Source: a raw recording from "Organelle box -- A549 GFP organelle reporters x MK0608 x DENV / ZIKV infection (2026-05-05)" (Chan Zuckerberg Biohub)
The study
Live A549 human lung adenocarcinoma cells carry one GFP organelle marker and one mCherry virus reporter, and are imaged with or without dengue or Zika virus, in the antiviral MK-0608 (blocks viral genome replication) or its solvent DMSO.

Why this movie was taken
It is one of 16 fields of the uninfected, 30 µM MK-0608 arm; sister wells hold uninfected and Zika-infected cells in DMSO. Fields of a well may overlap and are not independent. Top left: GFP-SEC61B (endoplasmic reticulum). Top right: label-free phase, one plane. Bottom left: mCherry pAL17, a Zika translocation sensor; from general knowledge, such sensors sit in the ER and move to the nucleus when cut by the viral protease. Bottom right: merge, GFP green, mCherry magenta. Spinning-disk confocal; 0.353 µm per pixel. Four frames, at 0, 6, 12 and 18 h after the first, so events between frames are unseen. GFP is a maximum projection that may miss part of the cell depth. Fluorescence is reduced in size, with gamma 0.7 and fixed contrast; bright parts may saturate. No bleaching, drift or focus correction was added.

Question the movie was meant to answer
Without virus but with the drug, how do the cells, their ER marker and the sensor look over 18 h?

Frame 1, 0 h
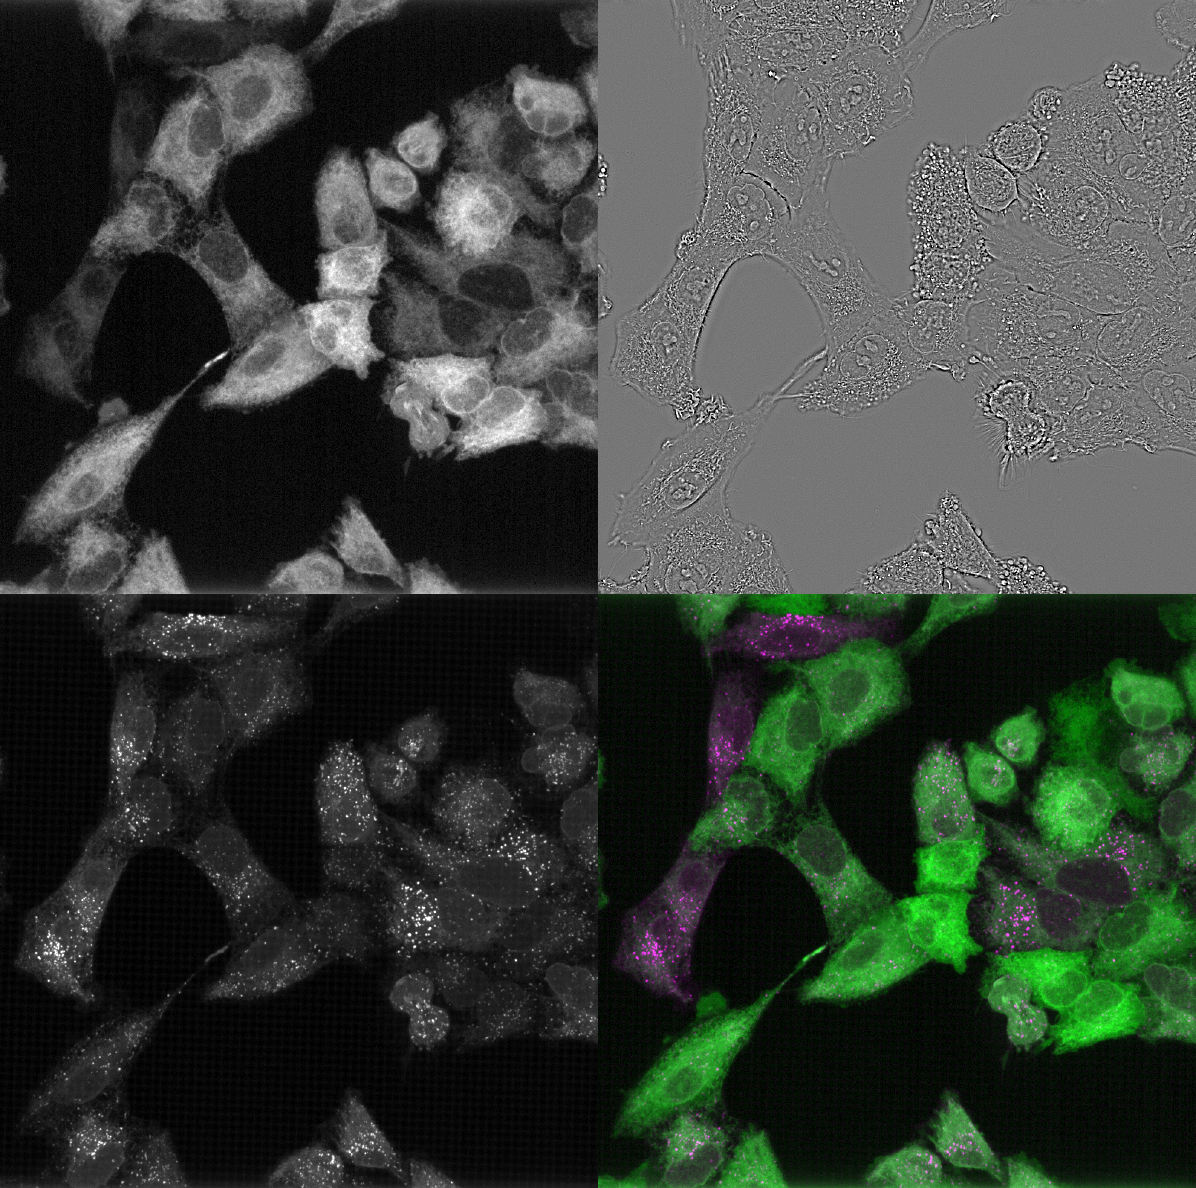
These A549 cells, an adherent epithelial line, are a test of drug without infection. GFP-SEC61B, a subunit of the translocon that passes new proteins into or across the ER membrane, outlines the ER and the continuous nuclear envelope. The pAL17 sensor should stay outside the nucleus unless Zika protease cuts it. MK-0608 is a nucleoside analogue aimed at viral RNA synthesis, so with no virus the movie probes what the drug does to the host and whether the sensor stays quiet.

At the start most cells look viable: they are spread and attached to neighbours, with nucleoli clear in phase, though over 40% of the field is still bare. Their ER is dense around dark, rimmed nuclei and thins to a lacy network at some edges. One elongated cell carries ER into a thin process reaching a neighbour, either a migration tail or a lingering division bridge. A dumbbell-shaped cell with retraction fibres, its neck little over half as wide as its lobes, is probably in cytokinesis, and the two small rounded cells nearby may be recent daughters. Marker levels differ widely between cells, probably reflecting expression.

The sensor has two pools. Its faint diffuse part follows the SEC61B network and draws a rim around many nuclei, as expected of an uncut sensor held in the ER. The rest sits in many, often perinuclear, puncta with no such ER pattern, perhaps mCherry in lysosomes or aggregates. No nucleus is strongly filled. Some cells are coarsely granular, but one frame cannot attribute that to the drug.

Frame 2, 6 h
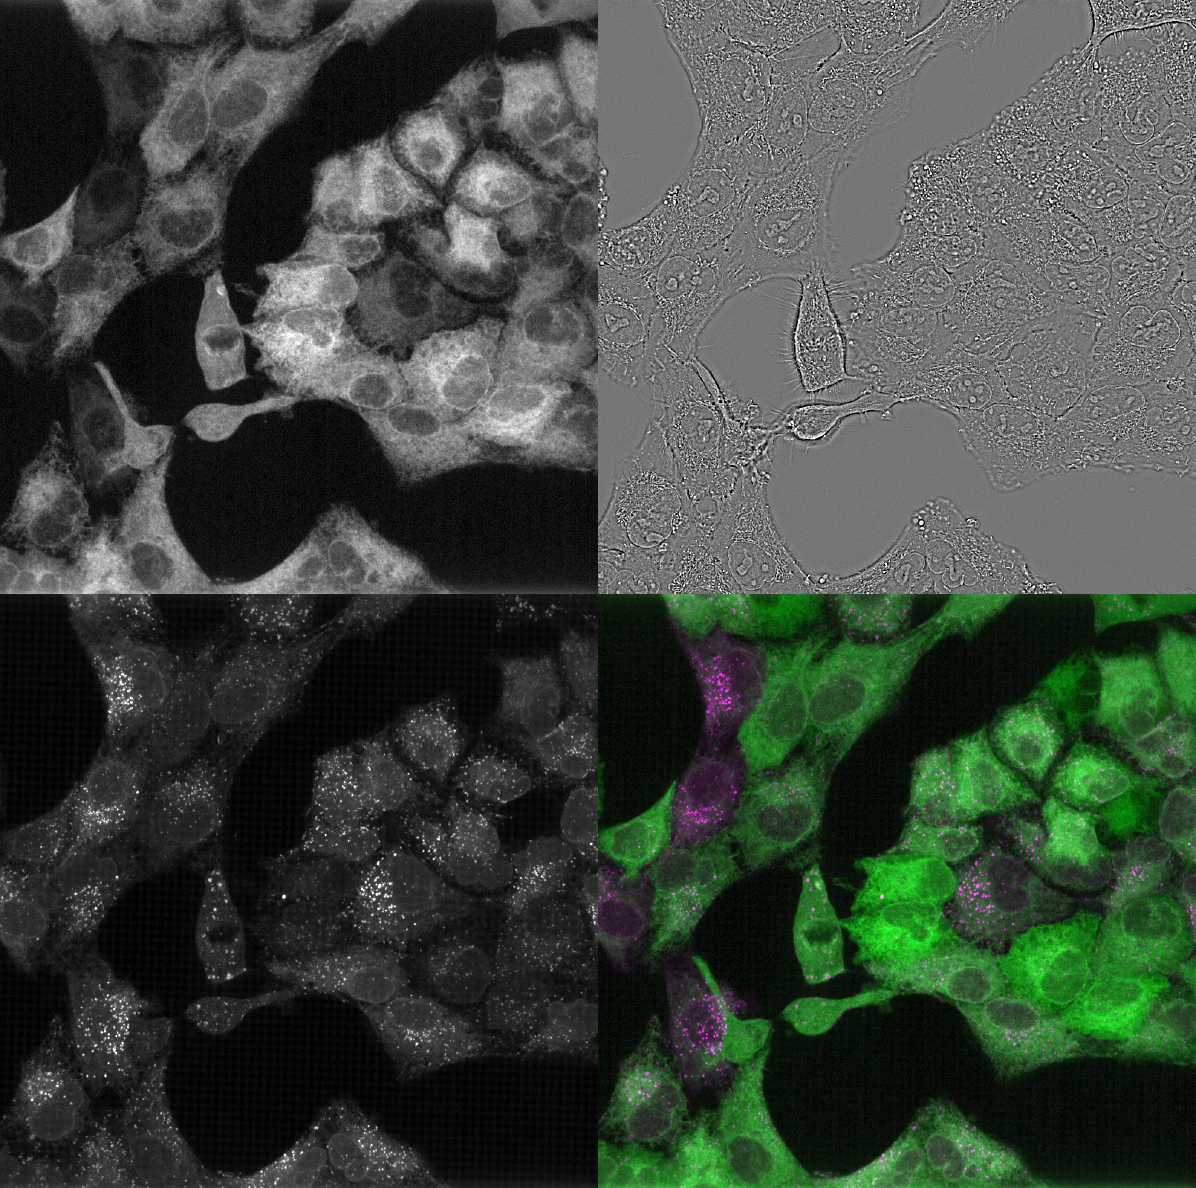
The cells keep moving, spreading and probably dividing, so six hours of MK-0608 has caused no obvious collapse. The larger island has closed ranks into a broad, flat sheet, and the small rounded cells and the dumbbell are no longer recognisable. That fits respreading after division, although individual cells cannot be followed across this gap.

A newly contracted cell between the groups is held by retraction fibres. SEC61B and the sensor are both excluded from a band across its middle, where phase shows no clear nucleus. This is probably a metaphase plate with the ER pushed aside, though a squeezed nucleus is possible. Two nearby cells have narrow bodies and long processes, perhaps from migration or retraction.

Elsewhere the ER stays reticular with intact nuclear rims. Some cells at the lower edge have clustered or lobed nuclei, which could reflect failed division, but one such nucleus was already visible at the start. Sensor puncta persist beside nuclei without strong nuclear accumulation, as expected without viral protease.

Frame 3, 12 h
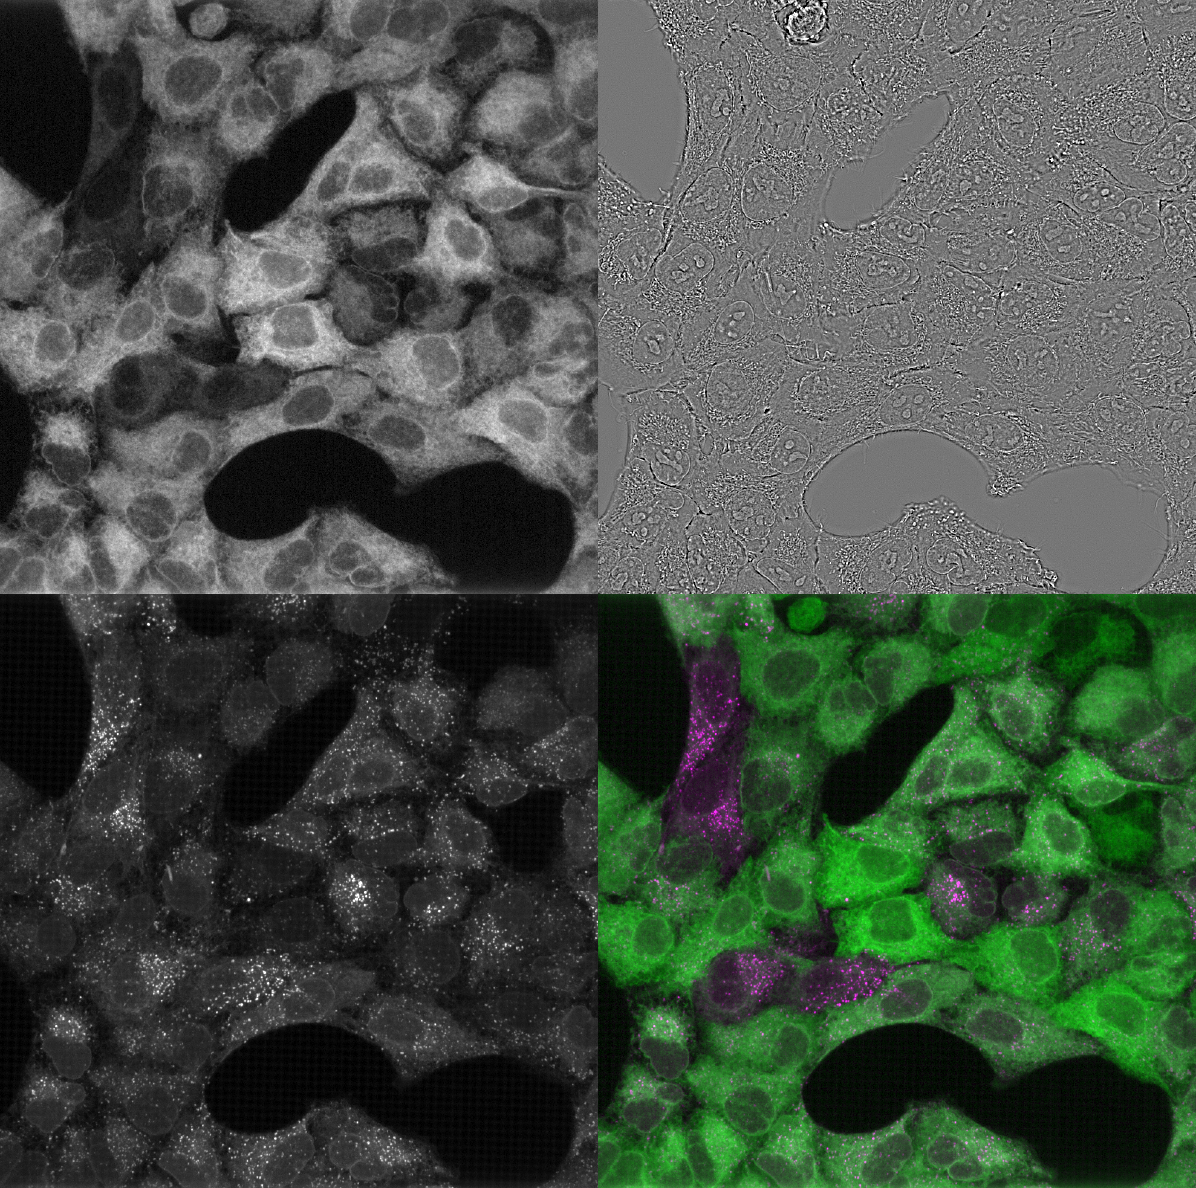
The two groups of cells have joined into an almost continuous sheet, and bare ground has halved since 6 h, from about 29% to 14% of the field. With 30 µM MK-0608 present, they can still migrate, spread and rebuild contacts. The field also looks more crowded, so division or cells moving in probably contributed. Most margins of the remaining gaps are smooth and rounded, which suggests edge cells pulling together, perhaps through actin cables; one ragged stretch below the lower gap looks more like crawling.

The contracted cell and its two narrow neighbours are no longer recognisable. Respreading would explain this, but the proposed metaphase remains unconfirmed. One weakly SEC61B-positive, sensor-rich cell near the lower gap is now replaced by two similar neighbours, possibly daughters, though one could have migrated in. A small round body at the upper edge has diffuse SEC61B, no clear nucleus and almost no sensor, so it could be dying or a low-sensor cell rounded for mitosis.

Most ER remains reticular with intact nuclear rims. Several nuclei are lobed or clustered, but so are many in uninfected DMSO cells, so the drug is not needed to produce them. Sensor puncta still gather beside nuclei without strong nuclear accumulation.

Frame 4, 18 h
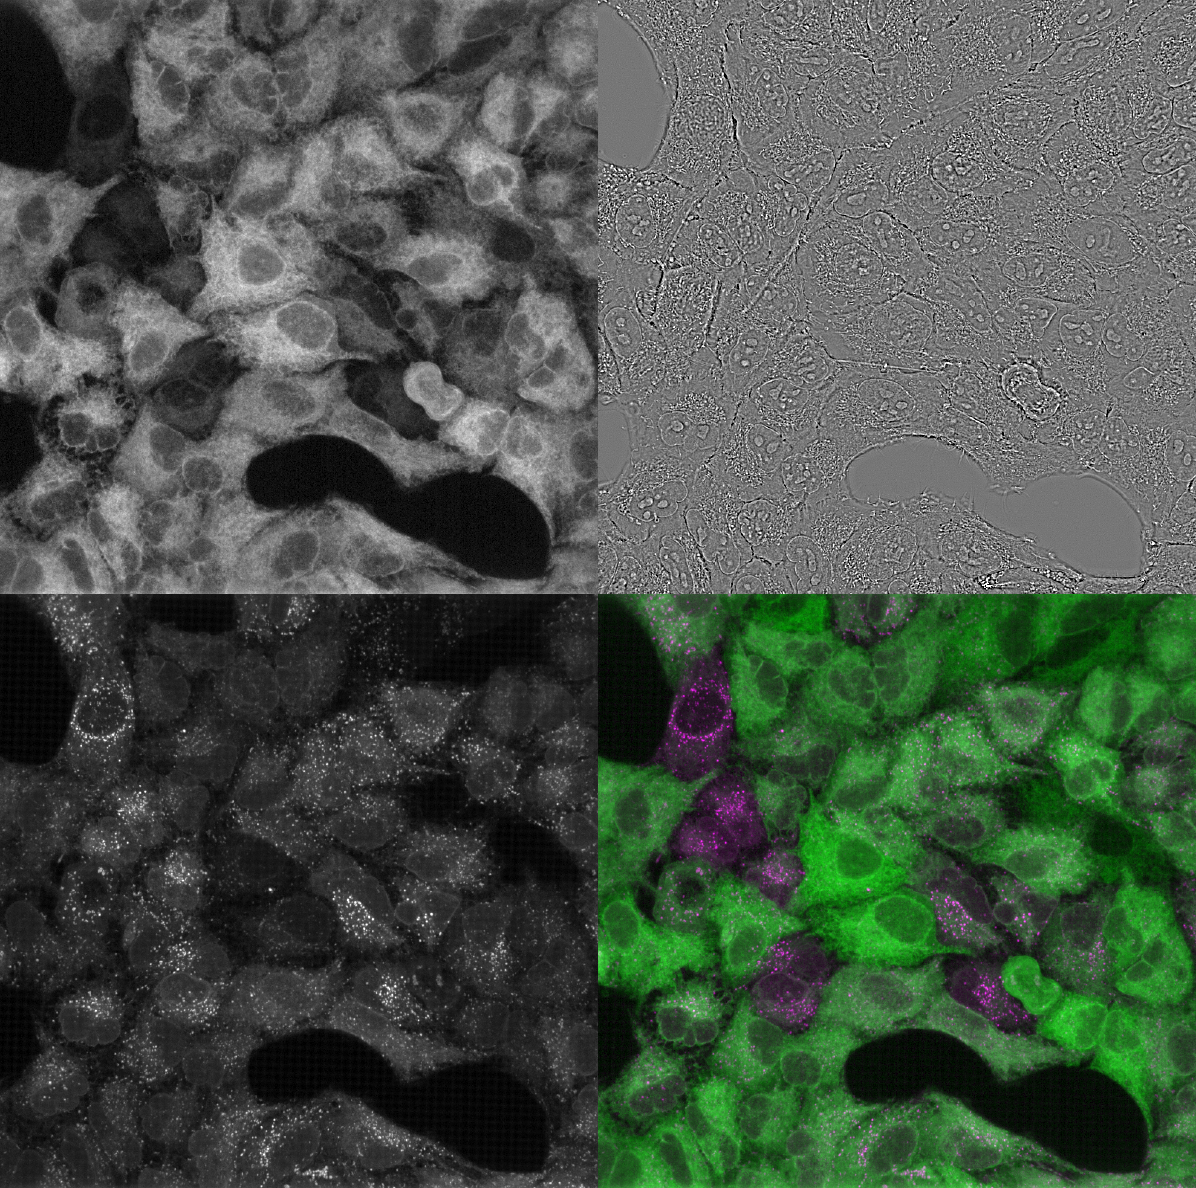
The sheet keeps sealing itself, and cells are entering and completing mitosis with the drug present. Cells have closed the slit-shaped upper gap and narrowed the lower one, so only about 8% of the field is bare; crawling, edge tension and crowding could all contribute. Above the lower gap, a rounded, SEC61B-rich cell has pinched into two lobes. Its neck is still about 10 µm across, against lobes of about 14 µm, so the furrow is only part-way in and the cell is very probably in early cytokinesis, with ER in both halves. Left of centre, another cell has lost its nuclear rim and nucleoli: SEC61B and sensor are both pushed out of a ragged central zone, which fits chromosomes at prometaphase. MK-0608 has not blocked division, though its rate cannot be judged.

In a sensor-rich cell beside the upper-left gap, puncta ring the nucleus without filling it. That nucleus looks mottled in phase, without distinct nucleoli, so the cell may be in prophase; whether this explains the ring is a guess. Elsewhere too the sensor leaves nuclei unfilled, so it stays quiet through 18 h.

Two SEC61B-bright cells in the middle, if they are the same ones, have moved only about 4 and 8 µm and keep intact nuclear rims. Lobed or clustered nuclei persist, including one in a lower-left cell with a lacy ER edge, possibly stressed. Similar nuclei are common in uninfected DMSO cells, so they are not evidence of drug damage.

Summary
A549 cells behave as a motile, proliferating epithelium. They crawl, spread, rejoin neighbours and share out their ER when they divide. SEC61B marks the ER and nuclear envelope. The sensor's diffuse part follows the same ER and nuclear rims, and without viral protease to cut it, it should stay out of the nucleus.

At 0 h the cells formed separate groups, with a dumbbell-shaped cell probably in cytokinesis. By 6 h the larger island had flattened into a sheet, and a contracted cell excluded both markers from its middle, possibly at metaphase. By 12 h the groups had merged around mostly smooth-edged gaps. By 18 h the slit-shaped upper gap had closed, the lower one had narrowed, a rounded cell was part-way through cytokinesis, and another had lost its nuclear rim, probably at prometaphase. Bare ground fell from about 43% to 29%, 14% and 8% of the field. Cells rose from roughly 35 to at least 55 by hand count, about in step with the ground covered, so spreading alone did not fill the gaps. Division, immigration or both added cells; six-hour gaps hide the shares.

Throughout, most cells kept reticular ER, intact nuclear rims and visible nucleoli. Sensor puncta stayed mostly beside nuclei, at a steady density per covered area, without strong nuclear accumulation.

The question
Largely answered for gross effects. With 30 µM MK-0608 and no virus, cells stay attached, migrate, close gaps and very probably divide (0 to 18 h). The ER shows no widespread collapse or fragmentation, and mean SEC61B signal over the cells does not fall. Typical nuclei hold about 0.7 to 0.8 of the sensor signal just outside them, much as in two uninfected DMSO fields. In a Zika-infected DMSO field, by contrast, several nuclei reach three to ten times their surroundings by 18 h and SEC61B gathers in bright clumps, so the quiet reading here is one the sensor can break.

The movie cannot exclude subtler effects on growth rate, nuclear shape, ER amount or mitochondria, which are unlabelled; that needs counts over many uninfected DMSO fields. Nor can it show that the drug blocks Zika, because no virus is present. It is one field of one well.

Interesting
1. Lobed or clustered nuclei appear in several cells, some already at 0 h. They also occur in uninfected DMSO fields, including one giant cell with five nuclei, so the drug is not needed to make them. They could reflect failed cytokinesis, polyploidy or overlapping cells. I am confident of the shapes but not the cause. Blind counts against DMSO, with DNA and membrane labels and frequent imaging, would test whether the drug changes their frequency.

2. The sensor splits into an ER-like diffuse pool and puncta that do not look like ER and often cluster beside the nucleus; in one cell at 18 h, perhaps in prophase, they ring it. They may be lysosomes holding mCherry, which keeps fluorescing there (PMC3931630), or aggregates. The mismatch is clear, their identity a guess. LysoTracker or LAMP1 labelling, and blocking lysosomal acidification or autophagy, would help. This matters because turnover could reduce the sensor available for cleavage.

3. Rounded gaps with smooth margins are present from 0 h and dominate at 12 and 18 h, suggesting edge tension, perhaps from actin cables. In other epithelia, concave edges favour purse-string closure and convex edges crawling, and the ER forms sheets at the first and tubules at the second (PMC12527913). I am moderately sure of tension, less of cables. Actin imaging, laser cutting and myosin inhibition could separate pulling from crawling, and sharper SEC61B imaging could test the ER link here.

